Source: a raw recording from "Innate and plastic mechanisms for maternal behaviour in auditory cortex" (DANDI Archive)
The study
The authors image calcium in excitatory or inhibitory neurons of the auditory cortex of female mice while playing pure tones, recorded pup distress calls, or calls morphed to be faster or slower. They ask how much of the cortex's sensitivity to pup calls is innate, and how experience with pups and oxytocin shape it.

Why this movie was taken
It is one of many recordings, collected to compare sound responses between pup-naive and pup-experienced females; nobody chose it for what it shows, and it may be uneventful. Mouse EV42 (C57BL/6) is a virgin female co-housed with a mother and litter. Left auditory cortex is imaged in vivo by two-photon microscopy, with a calcium indicator (not named) in excitatory neurons; a cell brightens as calcium rises with firing. Pure tones in half-octave steps were played, but sound times are not stored, so no change can be tied to a given tone. One grey panel; 230 frames, about 0.26 s apart, 0 to 58.62 s, cut from raw frames 956-1189 of 1450. Running mean of 5 frames (1.3 s) and slight spatial smoothing blur fast changes; contrast is fixed; motion and bleaching are uncorrected. Fine flickering grain is photon noise. Scale unknown; the picture may be rotated or mirrored.

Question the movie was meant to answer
Which cells, if any, change brightness during the tone session, when, for how long, and do they change together or separately?

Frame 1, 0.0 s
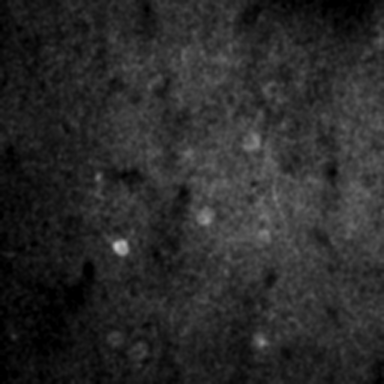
The excitatory neurons of this left auditory cortex sit in a dense felt of dendrites and axons, most of them nearly silent at any moment. In auditory cortex generally, tone input from the thalamus and neighbouring cortical cells drives a neuron to spike when the frequency suits its tuning; spikes open voltage-gated calcium channels, and the indicator brightens quickly, then fades over about a second or more as calcium is pumped out. The session asks which of these cells tones recruit in a virgin female that has lived with pups, a baseline for judging how experience alters sound coding.

At this moment, only a handful of cell bodies stand out from the diffuse neuropil signal. Several are faint rings, as expected when the indicator fills cytoplasm but not the nucleus, and probably hold low resting calcium. One compact cell is much brighter and filled through its centre; it may be firing, or it may be an overloaded cell with indicator in its nucleus, and a single frame cannot separate these. A few others are moderately bright. A thin process, probably a dendrite or axon, runs through the neuropil, and the dark gaps are probably blood vessels, which lack indicator, or their shadows.

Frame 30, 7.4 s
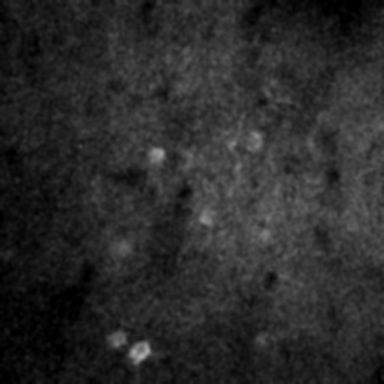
The bright compact cell had probably just fired: its calcium signal halves in about 1 s and is almost gone by 2.6 s. That drop argues against the overloaded, indicator-filled cell I considered earlier. In mouse cortex, virally expressed GCaMP6s signals halve in about 0.5 to 1.8 s on average (PMC4177405), so the speed fits the end of a burst, although the indicator here is unnamed and a small change of slice may add to the loss.

The population then stays mostly quiet until after 6.1 s. By 7.4 s, two neighbouring cells that had been faint rings have brightened, one of them more than fourfold and still with a dark nucleus, and a third cell some distance away has appeared from the neuropil. The first cell recovers slightly on the same schedule. Shared synaptic input, perhaps from a tone, could recruit them together. However, fine structure changes across the whole field from about 6.4 s, so the tissue is moving to a new depth just as they rise, and part of the coincidence may be optical. The steadier central cells barely change, so a depth shift alone is a poor explanation for the largest gain, and recruitment is sparse.

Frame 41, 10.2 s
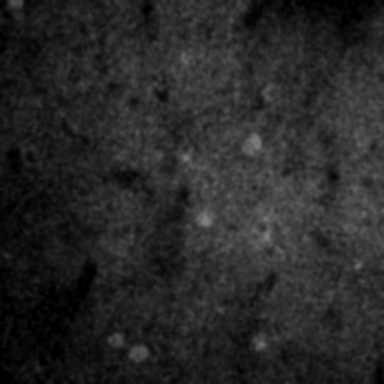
The cells that were bright at 7.4 s peak near 7.7 s and then clear their calcium, much as after a short burst. The stronger cell of the neighbouring pair loses half its gain by about 8.7 s, its weaker neighbour at a similar pace, and the distant compact cell sooner, by about 8.2 s; a diffuse cell sinks into the neuropil too. Most of this fall comes between 7.9 and 9.0 s, while the fine pattern of the surrounding tissue stays fairly steady, so extrusion of calcium and its release from the indicator explain it better than movement does.

Movement still adds to it. By about 8.7 s the pair's brighter cell and another ring-shaped cell are becoming filled discs, as if cut above or below the nucleus. After about 9 s the tissue shifts further: a cell body appears at the field's edge by 9.2 s and dark vessel-like gaps change outline. That newcomer need not be firing. The fall supports real activity, but the shared onset at 7.4 s came during a depth shift, so common input remains uncertain. One central cell stays bright throughout, so there is no uniform loss of signal.

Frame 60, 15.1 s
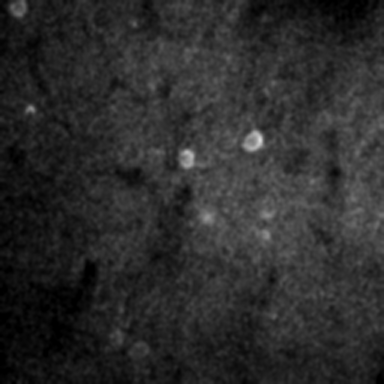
One excitatory neuron near the centre takes up calcium twice, and its neighbour once at the end of the interval. The first cell is barely visible at 11.0 s, becomes a bright compact disc that peaks at about 12.4 s, and falls to a small spot by 13.6 s. The surrounding tissue pattern barely changes through this rise and fall, so a brief burst followed by clearance is the best explanation. The cell returns as a ring by 14.3 s and at 15.1 s is about as bright as it was the first time. Its neighbour stays a dim disc until about 14.8 s, then becomes a bright ring by 15.1 s. The staggered rises suggest separate firing or different response delays, rather than one synchronous event.

The second rise is harder to read, because the tissue moves to another depth from about 13.8 s. The first cell's change from disc to ring means the plane now cuts through its nucleus, and between 14.3 and 15.1 s a cell at the field's edge reappears as a ring and a small spot emerges far away. Part of the gain may therefore be optical. Yet the central cell just below does not brighten similarly, which favours some real calcium entry. Several peripheral cells fade, from lower calcium, drift or both.

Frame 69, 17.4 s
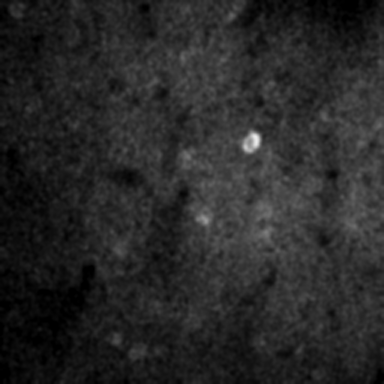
One excitatory neuron near the centre keeps accumulating calcium while its neighbour loses it, so the two are active separately. The brighter cell climbs from 15.1 s to a peak at about 15.9–16.4 s, keeping a similar outline and a darker nucleus. That favours real calcium entry from continued spiking over the optical gain I allowed for earlier. A short process at its upper pole, probably a proximal dendrite, shows best around the peak, as it would if calcium rose there too. Its signal then declines but is still strong at 17.4 s, as expected while pumps clear a large load; the soma's narrowing outline suggests that drift adds to the loss.

The neighbour fades steadily from about 15.4 s and is barely visible by 17.4 s. Two other cells surface weakly around 15.9–16.4 s and sink again, while peripheral cells dim; low activity or focus drift could explain these. The central cell below stays fairly steady, so recruitment remains sparse.

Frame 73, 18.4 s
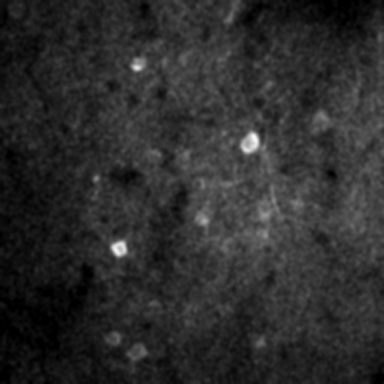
Two widely separated excitatory neurons join the active set, their calcium rising over the same second, probably from spiking. The one beside the dark, probably vascular, strip lies where the compact cell faded at the start of the recording, so it is probably that neuron firing again. It is a dim disc at 17.4 s, shows a dark nucleus by 17.9 s and is a bright ring by 18.4 s. The other, far across the field, is first detectable at about 17.7 s and then climbs alongside it. Because each frame averages 1.3 s, these steady ramps could hide abrupt onsets. Shared input, perhaps from a tone, is possible, but one coincidence cannot establish it.

The already active central neuron stops fading and brightens slightly as its outline widens again. That fits the drift I suspected, though renewed spiking may add to it. Fine processes and several faint cell bodies also emerge or sharpen from 17.9 s, so the plane is probably shifting. Yet the tissue showed a similar fine pattern at about 4 to 6 s, when both of these cells were dim, and the steady cell below barely changes now. Drift alone is therefore a poor explanation for the two large rises.

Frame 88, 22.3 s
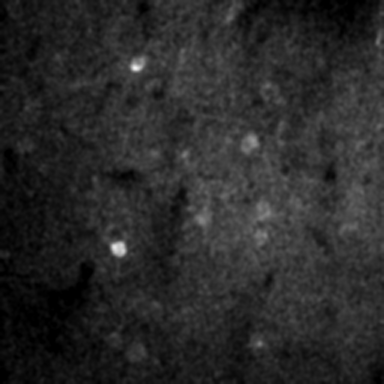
The largest active neuron clears its calcium on its own schedule, while the two that rose together also fluctuate together. The largest, beside the fine process, stays high to 18.9 s, drops steeply by 19.7 s, then sinks slowly and is dim by 22.3 s: probably extrusion and buffering after its spiking ended. The compact neuron near the dark, probably vascular, gap and the third cell, far across the field, both peak near 19 s, weaken until about 21.7 s and recover in part by 22.3 s. The distant cell dips earlier and relatively no less deeply, whereas the compact one stays strong throughout, which suggests a larger load or continued spiking. New spikes in both cells could cause the shared recovery, and that would suit common input.

A small change of slice could also produce it, because the fine pattern of the tissue wavers near 21.3 s and returns by 22.3 s, just as the two cells dip and recover. The largest cell changes from ring to filled disc while fine processes, clearest at 18.9 s, fade; those processes could also be losing dendritic calcium. By 22.3 s faint rings surface elsewhere as several peripheral cells dim. The moderately bright central cells change little.

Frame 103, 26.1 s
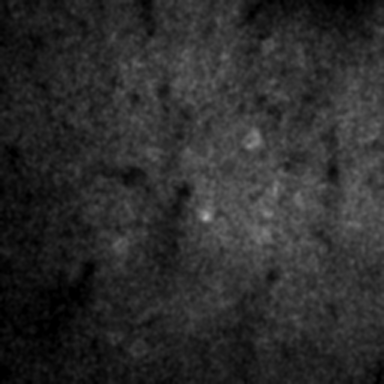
The two neurons that began brightening together before 18.4 s now lose their signal together, leaving no strongly active cell in the field. Both are brightest near 23.0 s, start to fade by 23.3 to 23.6 s, lose half their signal by about 24.4 s and are dim by 24.8 s. By 25.6 s the distant cell is almost undetectable and the one near the dark, probably vascular, gap only a faint patch. Signals lasting some five seconds probably need repeated spiking or slow clearance of a large load, and the paired rise, recovery and fall make common input more plausible.

Most of this loss is probably calcium clearance, because the fine pattern of the surrounding tissue stays steady until about 24.8 s. Only then, from about 25.1 s, does the tissue move clearly to a new depth: dark gaps change shape, bright processes at the field's edge disappear, and the steady central cell shifts and turns from disc to ring. That shift can have hidden only the last traces of the two cells. Near the centre, another cell shrinks to a brighter spot by 26.1 s, which may be either calcium entry or a new slice through it.

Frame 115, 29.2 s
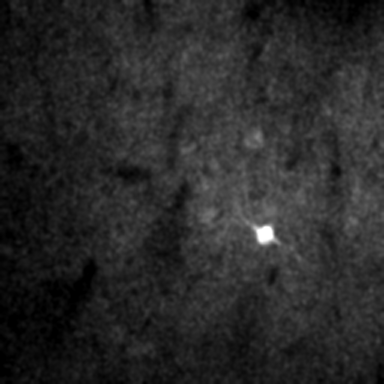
A single excitatory neuron takes on a very large calcium load, almost certainly from a burst of spikes, while the cells around it stay quiet. It is only a faint patch in the neuropil until 28.2 s, then is bright by 28.7 s and saturates the display by 29.2 s. Because each frame averages 1.3 s, this climb could hide a nearly instantaneous onset. Processes at opposite poles light up with the soma, one running up toward the centre and a thinner one leading away. These are probably dendrites, where back-propagating spikes open calcium channels in other cortical neurons, though one could be an axon.

The tissue finishes settling at its new depth by about 27 s, and as it does the spot near the centre spreads into a dimmer disc, so that spot's earlier brightness was probably partly a matter of slice. The fine pattern then holds steady while the neuron rises, and the steady central cell and the neuropil do not brighten, so drift cannot explain a rise this large. A tone may have driven this cell, but it fires without visible partners.

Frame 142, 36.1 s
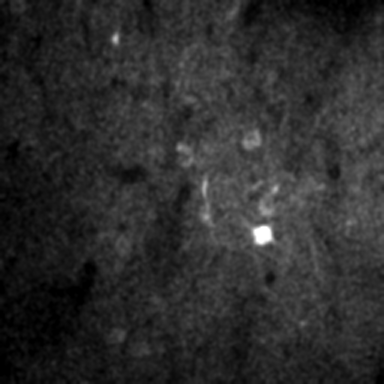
The strongly loaded neuron keeps its calcium very high for about seven seconds, much longer than a single brief burst would usually sustain, so it probably fires again. The core of its soma stays saturated throughout, but the saturated part shrinks from about 30 s to a minimum near 32.5 s, and both processes fade with it. By 33.8 s the soma has regained its full extent and the processes have reappeared. A second burst would refill soma and dendrites together like this. The fine pattern of the surrounding tissue changes little between 31 and 34 s, which favours calcium over drift. A faint ring does appear just above the cell at the low point, so a small shift is not excluded, and saturation hides the true peaks.

Between 34.8 and 36.1 s, much of the wider change is probably a new slice through the tissue. The steady central cell turns from disc to ring, other rings sharpen, and a neighbouring disc gives way to a thin upright process, probably a dendrite. A small spot far away, faint at 34.8 s, brightens too; real calcium entry there is possible. The loaded cell stays saturated through this shift, so its calcium signal is robust, but coordinated recruitment of the others is not established.

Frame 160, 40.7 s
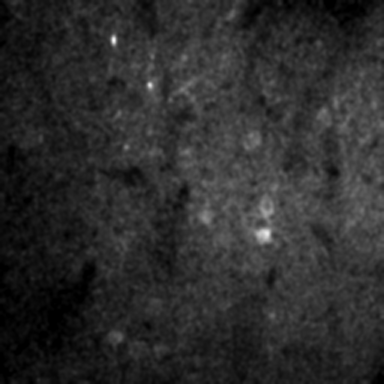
The heavily loaded neuron finally begins to clear its calcium, probably because its firing has slowed or stopped. The saturated part of its soma and the processes at both poles are all at their fullest near 37.6 s, consistent with spiking continuing until about then. All then decline together: the processes are nearly lost by 39.4 s, while the soma shrinks but keeps a saturated core until about 40 s and is much weaker at 40.7 s. Thin dendrites often clear faster than somata because they have more membrane per volume, but saturation hides how far the soma had already fallen, so that difference cannot be read here. The tissue starts to change depth from about 39.9 s, which probably adds to the steep final loss.

A peripheral cell separately brightens into a ring by 38.4 s and fades by 40.7 s, possibly a modest calcium rise. Two faint cells surface elsewhere after 38.4 s as the upright process disappears, so the slice is changing again. The distant small spot vanishes by 37.6 s and is brightest at 40.7 s, when another spot and a thin oblique process appear near it. These may be dendrites entering the plane, which weakens my earlier suggestion of calcium entry there.

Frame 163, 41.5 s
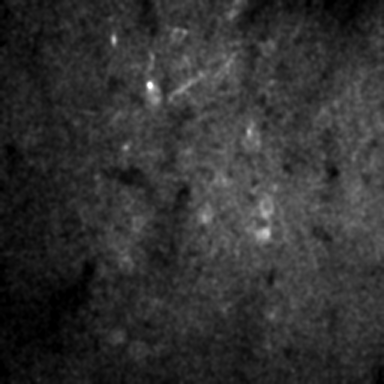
An excitatory neuron near the oblique process comes into view and probably also takes up calcium. At 40.7 s only its compact bright spot is clear; by 41.0 s a faint soma adjoins it, and by 41.5 s the spot saturates, the soma is brighter and a thin process leads away from the opposite side of the spot. This spot, which I treated as an isolated dendrite, is therefore probably part of this cell, perhaps the base of its dendrite, although overlap with another neurite is possible. Spiking would raise calcium in soma and dendrite together.

A changing slice is a strong rival explanation: the oblique process lengthens, a faint ring appears farther out, and a distant ring-shaped cell gains a bright spot at one pole. Meanwhile the other bright small spot weakens and several peripheral cells fade. The compact central soma also dims, while the ring beside it barely changes. With so many structures moving in and out of view, shared firing is not established.

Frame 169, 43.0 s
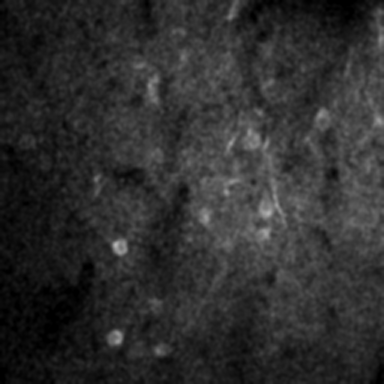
Most of this interval is probably the tissue moving to a new depth, which makes it hard to say which excitatory neurons are firing. The oblique process fades from 42.0 s and is gone by about 42.7 s, while other thin processes, probably dendrites, emerge around the central cells from 42.5 s. The upper central cell changes from ring to filled disc, and a small ring-shaped cell comes and goes. Calcium clearance would not explain this turnover of anatomy.

The neuron with the saturated spot loses it steadily after 41.7 s and becomes a dim, irregular soma. Clearance after spiking is possible, but the distant cell's polar spot also fades after about 42.2 s as its soma fills out, so my earlier suggestion of calcium uptake is weaker.

Two peripheral neurons become the brightest rings by 43.0 s, one newly visible from about 42.5 s, the other previously a faint disc. They rise nearly together and may be firing, but entering the plane at the level of their nuclei could produce the same change.

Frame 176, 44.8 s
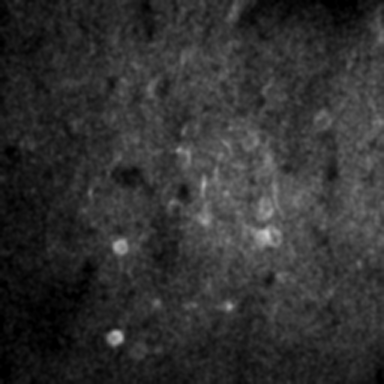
Another shift in depth dominates this interval, and it modulates even the brightest neurons. The two bright peripheral cells rise to about 43.8 s, dip together to a low near 44.3 to 44.5 s, the more central by about 40% and the outer by about 20%, and both start to recover by 44.8 s. The dip falls just as the fine structure of the field changes, so it is probably optical. The more central cell lies at the site of the compact neuron that was active at 18 to 23 s. Both may hold raised calcium, but their moment-to-moment changes cannot be separated from the slice.

The lower compact soma, the neuron that cleared its large load near 40 s, may be taking up calcium again. It changes little until 44.0 s, brightens by 44.3 s and is clearly stronger by 44.8 s, when a dim ring-shaped cell appears against it. Spiking could produce such a rise, but a thicker slice through the soma, or overlap with the newcomer, could do the same.

Evidence for the shift is broad: the long process beside these cells fades from 44.0 s, an upright process, probably a dendrite, emerges by 44.5 s, and the upper central cell and a cell beyond it turn from discs into faint rings. A distant small spot surfaces on the same schedule, so it need not be firing.

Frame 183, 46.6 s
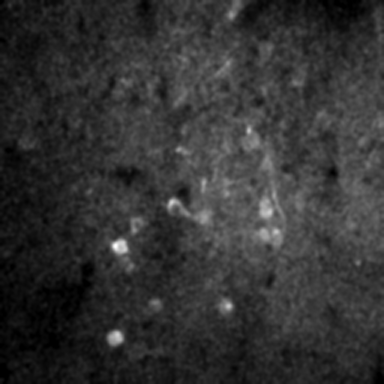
One excitatory neuron beside the dark, probably vascular, gap probably takes up calcium, though it also enters the plane. It is a faint crescent at 44.8 s, is a bright ring by 45.6–46.1 s and has begun to fade by 46.6 s. A thick process, probably its proximal dendrite, appears with it and runs toward a hazy neighbouring soma; spiking would load soma and dendrite together, but a slice along both could look the same. The image cannot show whether the two cells connect.

Depth is still changing. The upright dendrite-like process peaks near 45.3–45.6 s and fades as the long process beside the central cells returns. The lower compact soma peaks by about 45.3 s, then dims, while the cell above it fills in and brightens, so the rise I noted at 44.8 s was brief and may have been largely optical. The distant small spot broadens into a disc, so it probably belongs to a soma.

The two bright peripheral neurons rise together to a peak near 45.8 s and decline together by 46.6 s. The crescent-shaped cell and the distant spot peak within the same half second, and the neuropil brightens too. So many unrelated structures peaking at once suggest a common passage through the plane, although a shared burst of input cannot be excluded.

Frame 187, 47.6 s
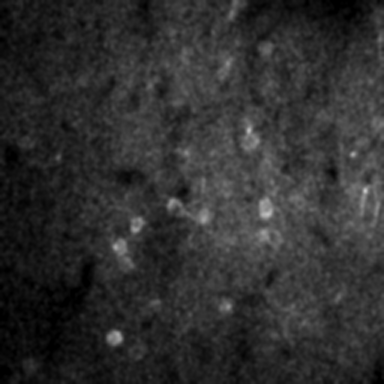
The two bright peripheral neurons go on losing the signal that peaked together near 45.8 s, probably from both calcium clearance and a changing slice. The more central soma loses about half of its signal between 46.6 and 47.6 s, the outer about a quarter. Different calcium loads could explain the unequal speeds, but so could different positions relative to the plane, so separate activity is not established. Just beside the more central cell, a small ring-shaped cell strengthens by 47.1–47.4 s and keeps a dark nucleus, so it may be taking up calcium, or its middle may simply be entering the plane.

The slice is changing again, which weakens both readings. The long process beside the central cells fades and is nearly gone by 47.4 s, just as two thin parallel processes, probably dendrites, appear near the field's edge. The soma with a bright polar spot becomes a clearer ring as that spot dims.

The cell beside the dark gap and its thick process weaken together while the hazy neighbour becomes more compact. Calcium clearance could explain the first change, but a new slice could explain both.

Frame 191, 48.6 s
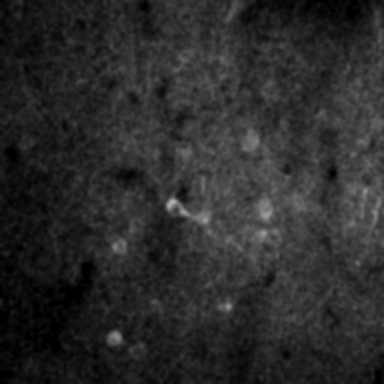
The neuron beside the dark, probably vascular, gap probably takes up calcium again, or comes back into the plane. Its soma and thick process, which had been weakening, brighten together from 47.9 s and are strong by 48.4–48.6 s, as renewed spiking would produce, while most other cells dim. A thin process emerges beyond the hazy neighbour by 48.1 s, is clearest near 48.4 s and then begins to fade. It roughly continues the thick process's course, so I would now guess that this dendrite runs past or across the neighbour rather than ending there, although the thin part could belong to the neighbour.

The small ring-shaped cell that strengthened by 47.4 s is nearly gone by 48.6 s, so that rise was brief. The polar spot disappears by 48.4 s as its soma becomes a smooth disc, and the upper central cell dims. These changes fit another shift in depth, so calcium clearance in the fading cells is not established.

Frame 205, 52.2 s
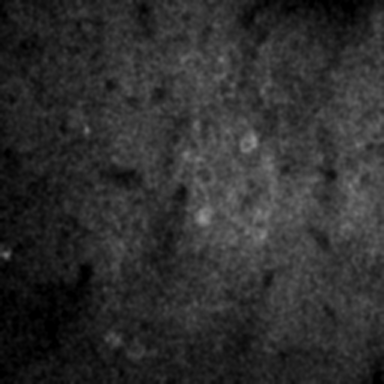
The excitatory neuron beside the dark, probably vascular, gap loses its signal mostly because it leaves the imaged plane, though calcium clearance may add to the loss. Its soma and thick process are still bright at 49.1 s, collapse together to a faint trace by 49.9 s and are gone by about 51.7 s. Thin dendrite-like processes elsewhere vanish on nearly the same schedule, which points to depth change. The hazy neighbour instead becomes a compact soma by 49.9 s and stays bright, so it is a separate cell, and its signal does not depend on the process beside it.

The soma that had lost its polar spot opens into a ring by 50.4–51.7 s, and an upright process near the central cells appears around 50.4 s and fades by 52.2 s, more signs of a moving slice. Of the two bright peripheral neurons, the more central is nearly lost by 49.9 s, while the outer declines gradually to 52.2 s. That slower fall could be calcium clearance. No neuron shows a convincing new burst.

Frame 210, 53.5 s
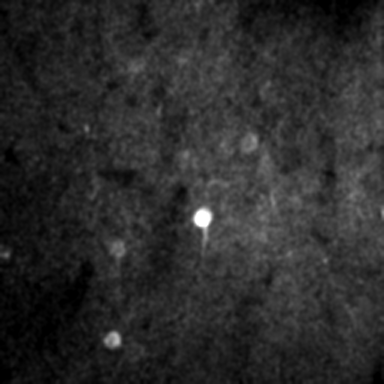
A compact excitatory neuron near the centre, beside the dark, probably vascular, gap, takes on a very large calcium load, almost certainly from a burst of spikes. It is the lower central cell that had stayed moderately visible and fairly steady until now. Its soma is unchanged until 52.7 s, clearly brighter by 53.0 s and saturates the display by 53.2 s. A process at one pole appears with this rise and is visible farther out by 53.5 s. It is probably a dendrite loading along with the soma, its faint far end simply becoming detectable; an axon is possible.

Three other neurons climb over the same half second. The outer peripheral cell goes from a faint disc to a bright soma, probably from spiking too. The compact cell that was active at 18 to 23 s surfaces more weakly with a thin process, and its distant partner from that time becomes faintly visible alongside it. Four cells rising together make shared input, perhaps from a tone, more plausible, though the averaging could blur different onsets together.

Fine processes emerge elsewhere, but the overall tissue pattern has been steady since about 50 s and the ring above the bursting cell changes little in brightness. A depth shift is therefore a poor explanation for the large rises; it could still contribute to the faint ones.

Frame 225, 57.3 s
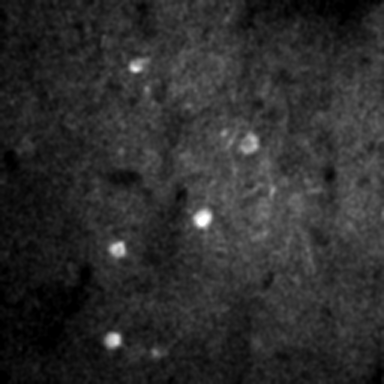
Two excitatory neurons probably fire again as the two that burst earlier slowly clear their calcium. The central neuron's dendrite-like process is longest near 54.0–54.3 s, halves within about 0.7 s and is nearly lost by 56.1 s. The rim of its soma starts to decline at the same time but takes about twice as long to halve, while its core remains very bright. Faster clearance from the thin process fits this, though the saturated soma makes the comparison uncertain. Its peripheral partner peaks later, around 54.3–55.3 s, with a thin curved process of its own, then declines gradually, so the paired rise does not mean the two cells stay locked together.

The weaker compact neuron and the cell far across the field keep moving as a pair. Both reach a small peak near 54.0 s, fade almost to nothing by 56.1 s and are bright again by 57.3 s, the distant one with a short process at one pole. The ring above the central neuron also brightens from 56.8 s. Fine processes beside that ring change, so a small optical contribution is possible, but the wider tissue pattern stays much as it was at 55 s, when both cells were dim. Renewed spiking is therefore the better explanation for the pair, and shared input is more plausible than a chance coincidence.

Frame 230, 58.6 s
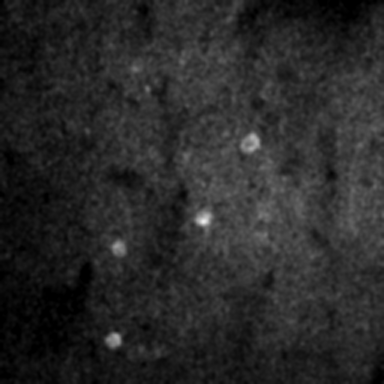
The active excitatory neurons lose signal as the recording ends, mostly in a way that calcium clearance would explain. The cell far across the field that had just brightened falls fastest: it dims from 57.6 s, its short process is lost by about 58.1 s, and only a faint trace remains at 58.6 s. A brief burst could clear this quickly. Its compact partner starts to fall just afterwards and keeps more of its signal. Fine processes near the upper central ring vanish from 57.6 s and others fade by 58.4 s, so a small change of slice may add to the losses, but the wider tissue pattern alters little.

The central neuron that burst at 53 s shrinks and dims steadily but keeps a bright core, as expected if a large load were still being pumped out. The two bright neurons on its far side from the ring weaken unequally, the nearer one more. The ring itself goes on brightening around its darker nucleus until about 58.1 s and then begins to fade, so it was probably taking up calcium later than the others, and signal is not lost uniformly. Activity in this stretch remains sparse, with only the one pair clearly moving together.

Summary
Excitatory neurons in auditory cortex integrate synaptic input and spike. Calcium then enters and the indicator brightens until pumps clear it. Here most cells stayed quiet in a dim neuropil while a few took up calcium. One compact cell was bright at 0 s, faded within about 2.6 s, and fired again later. Several cells rose together by 7.4 s, during a depth shift. A central ring-shaped neuron peaked near 16 s and stayed high to about 18.9 s; the compact cell and a distant partner rose together by 18.4 s, dipped and recovered together, and faded together after 23 s. Another neuron rose abruptly at 28.7 s, dipped near 32.5 s, refilled and stayed very bright to about 39 s. From 41 to 49 s, dendrite-like processes and somata repeatedly entered and left the plane, so most changes then are ambiguous. A central cell that had been fairly steady brightened strongly at 53.2 s with a process and a peripheral partner, then slowly cleared. Spiking is inferred throughout from calcium.

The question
The movie answers this partly. The clearest activations are the neuron loaded from 28.7 to about 39 s and the central neuron from 53.2 s, still bright at 58.6 s: both rose while the fine pattern of the tissue was steady. The central ring-shaped neuron near 16–19 s is also convincing, and so is the compact cell with its distant partner at 18–25 s and 53–58 s, because the tissue then lay at a similar depth to 3–6 s and 50–52 s, when both were dim. Signals lasted from one or two seconds to about ten. Some cells changed alone, while two pairs moved together. Clear depth shifts near 7, 9, 14–17, 25–27 and 40–49 s make many smaller changes uncertain, and the 1.3 s averaging hides true onsets. Nothing can be assigned to a tone, so tuning and any effect of pup experience remain unanswered.

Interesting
1. One neuron held very high calcium for about ten seconds, with a dip and a refill, while the surrounding pattern stayed steady. This could mean repeated bursts, persistent firing or abnormal calcium handling. In a pup-call recording of apparently the same field, this site stayed dim, though perhaps at another depth, and the central cell showed a similar plateau of about five seconds with a dip. I am fairly sure of the signal, not of its cause. Cell-attached recording during imaging would separate these.

2. The compact cell and its distant partner rose in step near 18.4, 22.8, 54.0 and 57.3 s (correlation 0.91 within the steady-depth stretches). They may share input; a small shared wobble of depth remains possible for the 22 s dip. In the pup-call recording their correlation was weaker, 0.46. My confidence in a shared drive is moderate, because the events are few. A calcium-insensitive second label, motion correction and tone times over the full session would test this.

3. The central neuron's process lost signal about twice as fast as the rim of its soma after 54.3 s, although both began to fall together. Faster clearance from thin processes would explain it: in neocortical pyramidal neurons, calcium signals decay about twice as fast in spines as in dendrites, partly from their higher surface-to-volume ratio (PMC2034355). Somatic saturation could mimic it, and hides the comparison in the earlier neuron. My confidence is low to moderate. Fast volumetric imaging without saturation would test it.

